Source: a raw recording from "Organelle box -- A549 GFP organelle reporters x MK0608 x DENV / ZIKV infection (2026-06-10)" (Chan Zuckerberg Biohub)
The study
Live A549 human lung adenocarcinoma cells, each well carrying one GFP organelle marker and one mCherry virus reporter, are filmed with or without dengue or Zika virus, and with the replication inhibitor MK-0608 or its solvent DMSO.

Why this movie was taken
It is one of 16 fields of well C5 (Zika virus plus DMSO vehicle), part of a collection comparing organelles and reporters across infection and drug arms; it was not chosen for what it shows. Top left: GFP-TOMM20 (mitochondrial outer membrane), maximum projection that may not span the whole cell depth. Top right: label-free phase, one plane. Bottom left: mCherry pAL17, a ZIKV translocation sensor (from general knowledge, not the record: such sensors are anchored in the ER and are designed to move to the nucleus when cut by the viral protease). Bottom right: merge, GFP green, mCherry magenta. Spinning-disk confocal, 0.352 µm per pixel, gamma 0.7, fixed contrast; bright parts can saturate. Four frames at 0, 6, 12 and 18 h after the first; filming began a few hours after virus was added, dose not given. Cells can move, divide or detach unseen between frames. No bleaching, drift or focus correction.

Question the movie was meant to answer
Do the sensor's distribution, the mitochondria or the cells' appearance change over 18 h in this virus-exposed well, and if so, how and in which cells?

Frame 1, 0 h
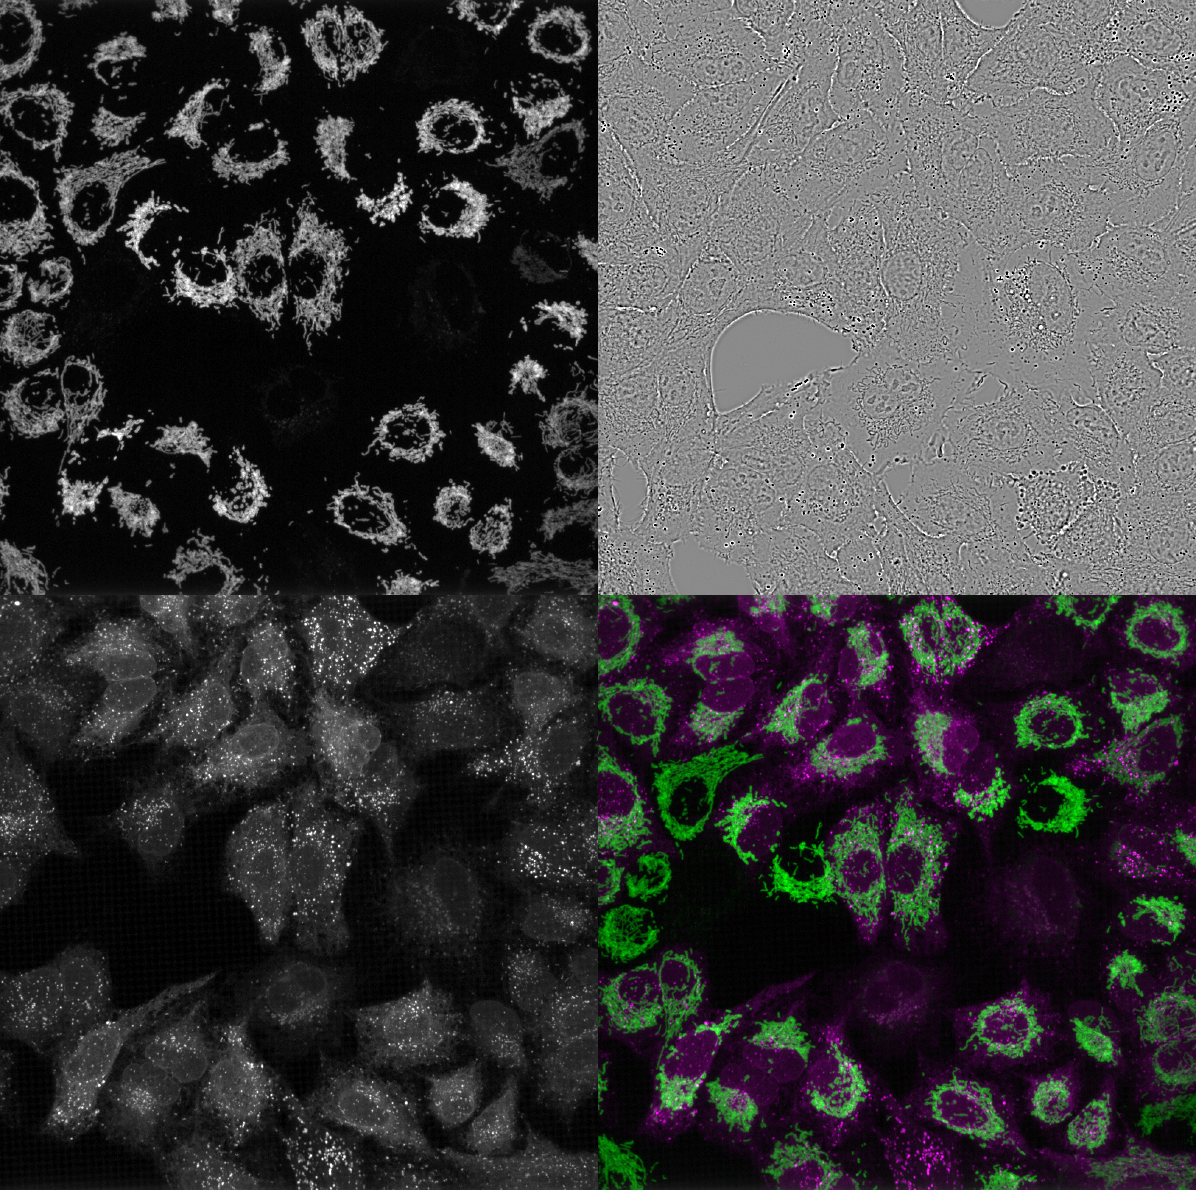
These A549 lung epithelial cells can support Zika virus, a positive-strand RNA virus that translates its polyprotein and replicates its genome on remodelled ER membranes. The viral NS2B-3 protease cuts that polyprotein; sensors like pAL17 are generally built so that the same cut frees mCherry from the ER to enter the nucleus. TOMM20 outlines the mitochondria, which contact the ER, supply ATP and host MAVS antiviral signalling, and constantly fuse and divide. With only DMSO present, replication is not drug-blocked, so the movie asks whether infection becomes visible.

A few hours after virus addition, the cells still look healthy: they lie flat in a nearly confluent sheet with clear nuclei, and no widespread rounding is evident. Mitochondria gather around nuclei, already varying from long tubules in a spindle-shaped cell and an adjacent pair to short, crowded pieces in neighbours, so fragmentation alone cannot mark infection here. The sensor is mostly diffuse through the cell body with bright puncta, possibly lysosomal mCherry or aggregates. Several nuclei carry moderate signal, but none stands far above its cytoplasm, so clear translocation is not established. Expression is mosaic: some TOMM20-bright cells have almost no sensor and could not report protease activity, while some sensor-positive cells have scarcely any TOMM20.

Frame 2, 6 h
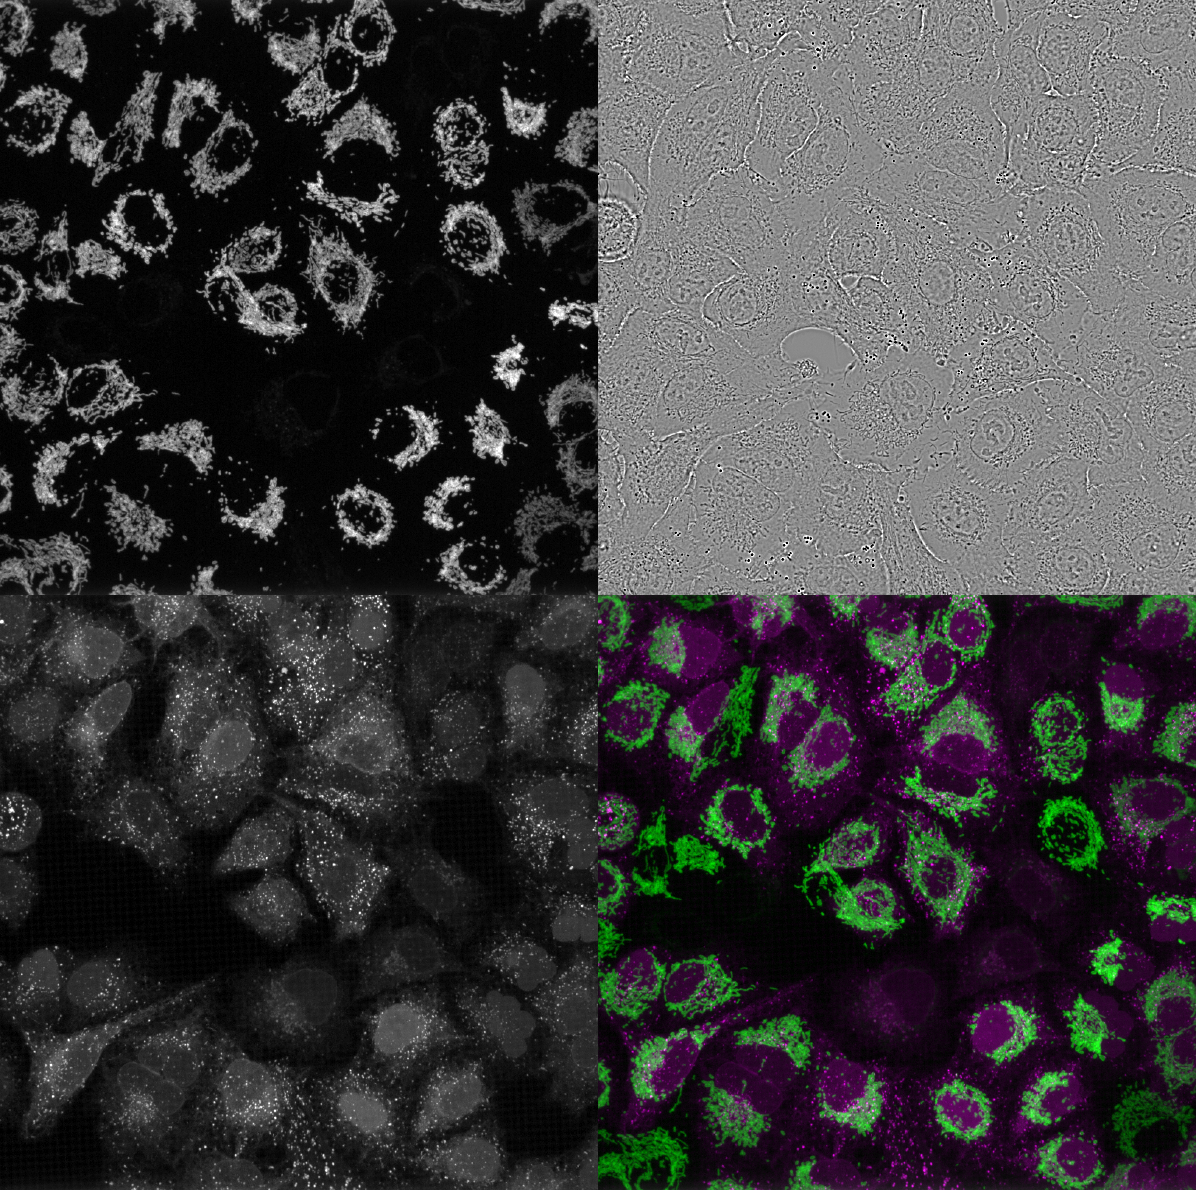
Some cells now concentrate the sensor in the nucleus, the change expected if newly made NS2B-3 protease is cutting it loose from the ER. The clearest are several cells in the lower right part of the sheet and a few near its upper edge, whose nuclei outshine their cytoplasm; many neighbours stay diffuse and punctate. Such patchiness fits cells infected at different times. Only about five nuclei reach three times the signal around them, and uninfected wells filmed the same way show one or two, so the shift is just emerging and differing expression could still contribute to the weaker cases.

One sensor-positive nucleus in the lower right, smooth at 0 h, has become several-lobed, with its mitochondria packed against the lobed side. Its sensor is only modestly nuclear, so the deformation does not wait for full conversion.

Mitochondria have shortened into beads and stubby rods in some cells, though the change across the sheet is small, and a central cell keeps long tubules. In one sensor-shifted cell they form a crescent beside the nucleus, where a ring lay in probably the same cell earlier. Remodelled ER might be displacing them, though crescents already existed at 0 h.

The sheet remains viable and motile, spreading over most of its largest gap. Two small sensor-positive cells replace one of the central pair, probably after division. One rounded cell at the left edge could be mitotic or dying.

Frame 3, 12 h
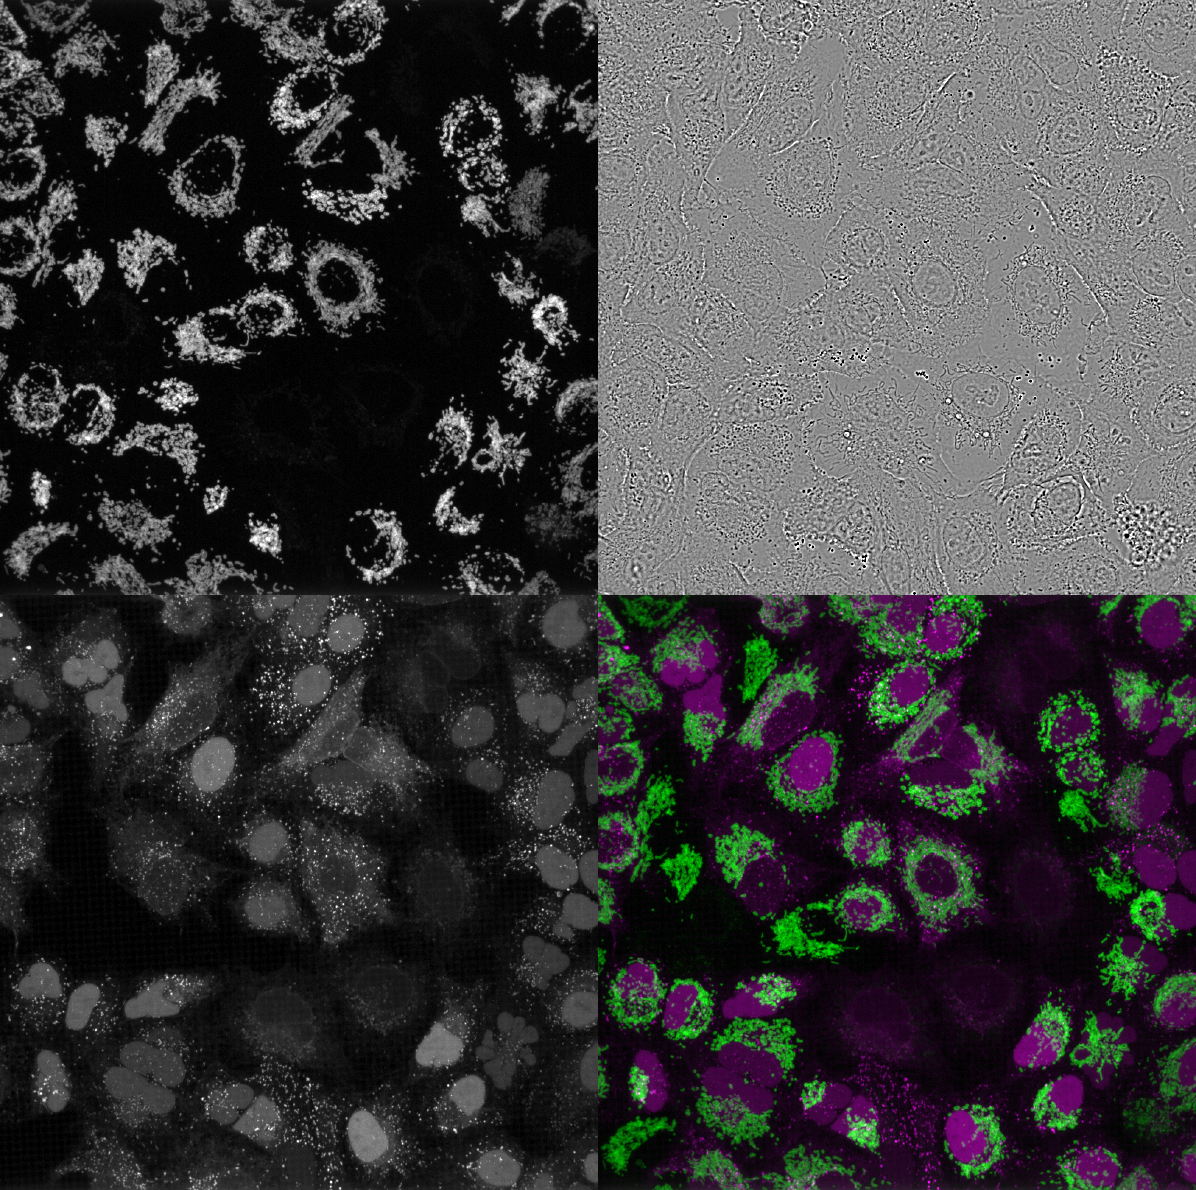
ZIKV protease activity has probably spread through much of the sheet: about 27 nuclei now hold at least three times the sensor signal of their surroundings, against about five at 6 h. Nuclei along both sides and the lower part outshine a dimmed cytoplasm, so redistribution fits better than extra expression alone. Uninfected wells show none at this time, and Zika-exposed wells with MK-0608 almost none, which ties the shift to viral replication rather than background cleavage. The large central cell and its dim neighbours remain diffuse, perhaps because they are uninfected, at an earlier stage or expressing too little sensor.

Mitochondria have shortened further, with swollen-looking beads and small rings in many cells. The two small cells beside the central cell, now partly converted, are beaded; the central cell, with its sensor still diffuse, has lost many long tubules but keeps a dense mesh of short ones. Some shortening therefore occurs without translocation and could include a general stress or imaging response.

Several sensor-bright nuclei are indented or lobed, including two in the upper left; the nucleus already lobed at 6 h in the lower right has deepened its clefts into a flower, with mitochondria filling its centre. In Zika-infected glioblastoma cells the compacted ER beside the nucleus bends it into a bean shape (PMC8699624). Deepening over two intervals suits gradual pushing or pulling better than a single failed division, although that is not excluded.

Near that cell, a coarsely blebbed, TOMM20-dim cell is probably dying, while most of the sheet stays attached and the former gap is covered.

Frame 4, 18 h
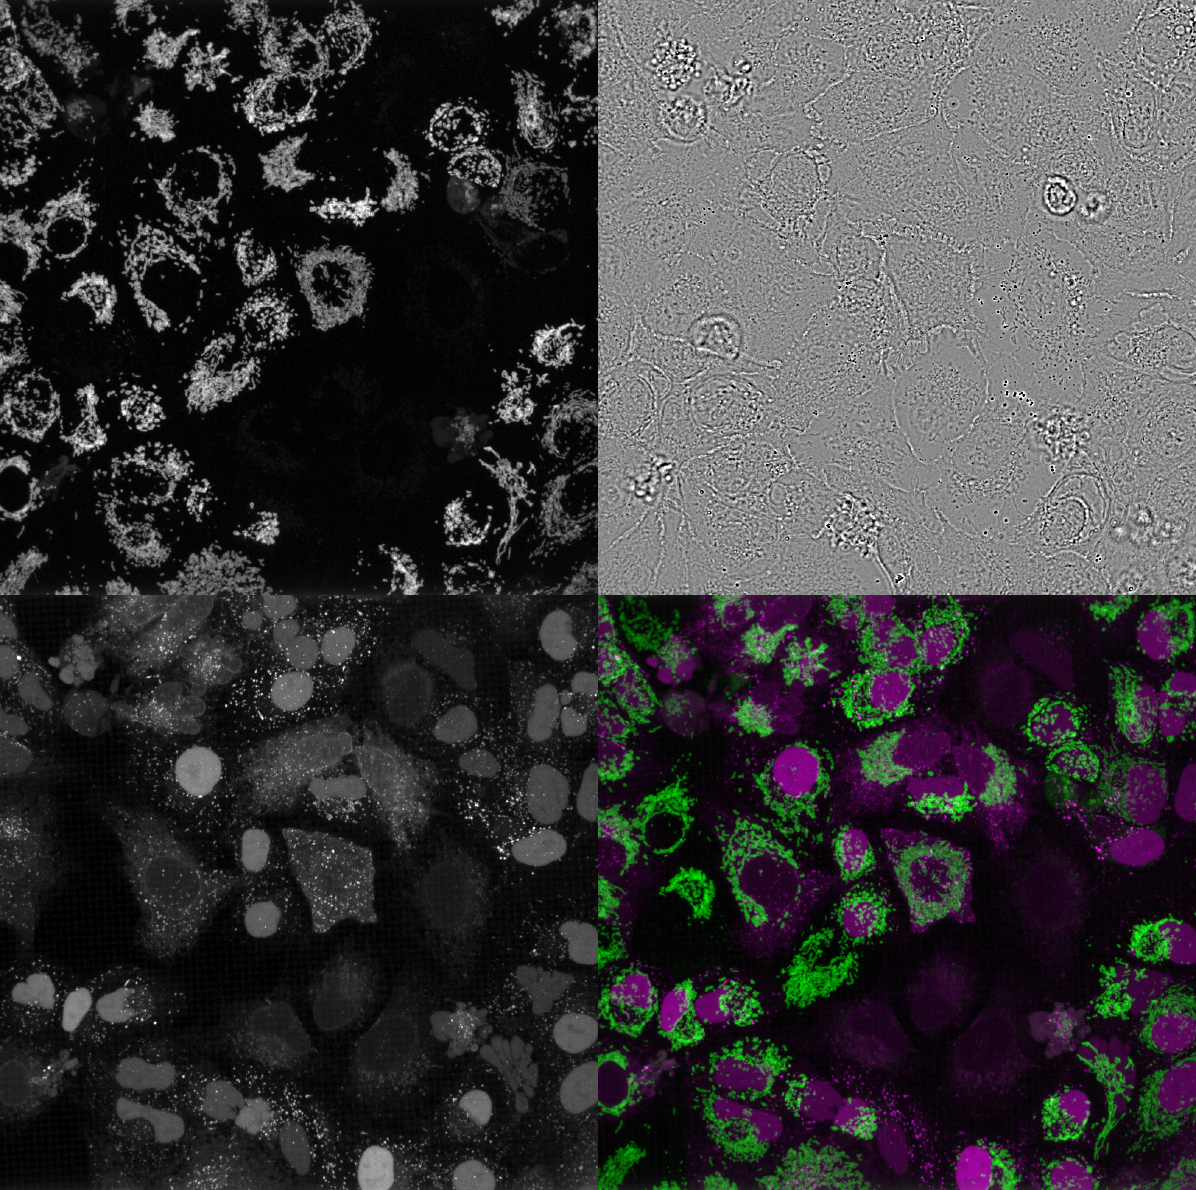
Cell death is now becoming part of the response: in phase, rounded or coarsely blebbed cells have appeared at several sites among a mostly attached sheet. One in the lower right sits where a cell with strongly nuclear sensor lay at 12 h, probably the same cell; its sensor now fills the blebs and its TOMM20 is dim and blurred. In the upper left, a blebbed cell and a rounded one occupy the place of two cells whose nuclei were lobed and full of sensor, and blebbing at two lower sites also falls where converted nuclei lay. This looks like apoptosis, plausibly virus-induced: in other A549 work, cells replicating Zika died more often than uninfected neighbours (PMC5850402). A rounded cell in the left half carries almost no sensor or TOMM20, so it could be mitotic or an unreported infection.

Conversion is otherwise nearly level, with about as many strongly nuclear cells as at 12 h, but protease activity probably continues, since the two small cells beside the large central cell now hold the sensor almost entirely in compact nuclei. The central cell itself stays diffuse, as do a large cell to its left and a pair above it, so conversion remains cell-specific.

Mitochondria are beaded in many sensor-shifted cells, while the unconverted central cell keeps its dense mesh. The cell with the flower-shaped nucleus, now drawn out into a fan, carries long tubules along it, so a converted cell can still form elongated mitochondria and its lobed nucleus did not mean imminent death.

Uninfected wells still show no comparable nuclear shift, and MK-0608 wells only a few strongly converted nuclei, so the sensor change is best attributed to Zika replication; the cause of each death is less certain.

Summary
Zika virus translates its polyprotein at the ER, where NS2B-3 protease cuts it. A sensor of this type should release mCherry to the nucleus when cut. At 0 h the A549 sheet was nearly confluent, with the sensor mostly diffuse and punctate and mitochondria already varied. By 6 h a few cells (about five) had nuclei much brighter than their surroundings, and one nucleus had become lobed. By 12 h about 27 sensor-positive cells held the signal mainly in the nucleus over a dimmed cytoplasm, as expected if cleavage had spread, and more nuclei were lobed or indented. Mitochondria shortened across the sheet through 18 h, by about 30% in mean segment length. By 18 h two small cells, probably daughters of one of the initial central pair, had completed the shift, while the central cell remained diffuse. Rounded or blebbed cells had appeared at several sites, most of them where sensor-shifted cells lay at 12 h, although most of the sheet stayed attached. At least one cell with a shifted sensor carried long mitochondrial tubules at 18 h.

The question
Largely yes. Sensor redistribution is clear: sparse at 6 h, widespread at 12 h and maintained at 18 h, with unconverted cells remaining, including the central cell and dim neighbours. In two fields of an uninfected well no more than two nuclei reached the same contrast at any time; in two Zika-exposed fields with MK-0608 at most one did at 12 h and four or five at 18 h. Background cleavage, expression or imaging alone therefore do not explain it, and conversion depends on replication. Mitochondria shortened more than in the uninfected fields (about 10%), and a second Zika field without drug agreed (about 40%). The response is not uniform: converted small cells are beaded, the unconverted central cell loses long tubules but keeps a mesh, and one converted cell has long tubules. Zika fragments mitochondria in neural cells (PMC7785723), so a viral contribution is plausible. Appearance changes late: one blebbed cell at 12 h, several rounded or blebbed cells at 18 h. Six-hour gaps make cell identity and the order of events uncertain, and fields of one well are not independent replicates.

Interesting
Lobed nuclei: one nucleus is smooth at 0 h, lobed at 6 h, flower-shaped around its mitochondria at 12 h and a fan at 18 h; others are indented by 12 h. Two cells with lobed nuclei in the upper left are probably among those blebbed or rounded at 18 h, yet the flower cell survives. Perinuclear replication sites or cytoskeletal cages might deform them, and gradual deepening makes a single failed division less likely. The shapes are clear, the cause is not. Film mock and MK-0608 wells with a nuclear dye, then stain lamin, tubulin and NS3 or double-stranded RNA.

Persistent puncta: sensor puncta remain around many converted nuclei after the diffuse cytoplasm dims. They are as numerous in uninfected wells, so infection does not make them. They may be a pool the protease cannot reach, such as lysosomal mCherry or aggregates. Persistence is fairly sure, identity is a guess. Test with LysoTracker, an ER marker and a cleavage-resistant sensor.

Paired conversion: the two small cells are diffuse at 6 h, partly nuclear at 12 h and almost fully nuclear at 18 h, while the adjacent central cell is not. Daughters may inherit infection from their mother and progress together. Confidence is low with one pair and an unseen division; film every 10 to 15 minutes and compare sister with neighbour timing, with NS3 staining at the end.

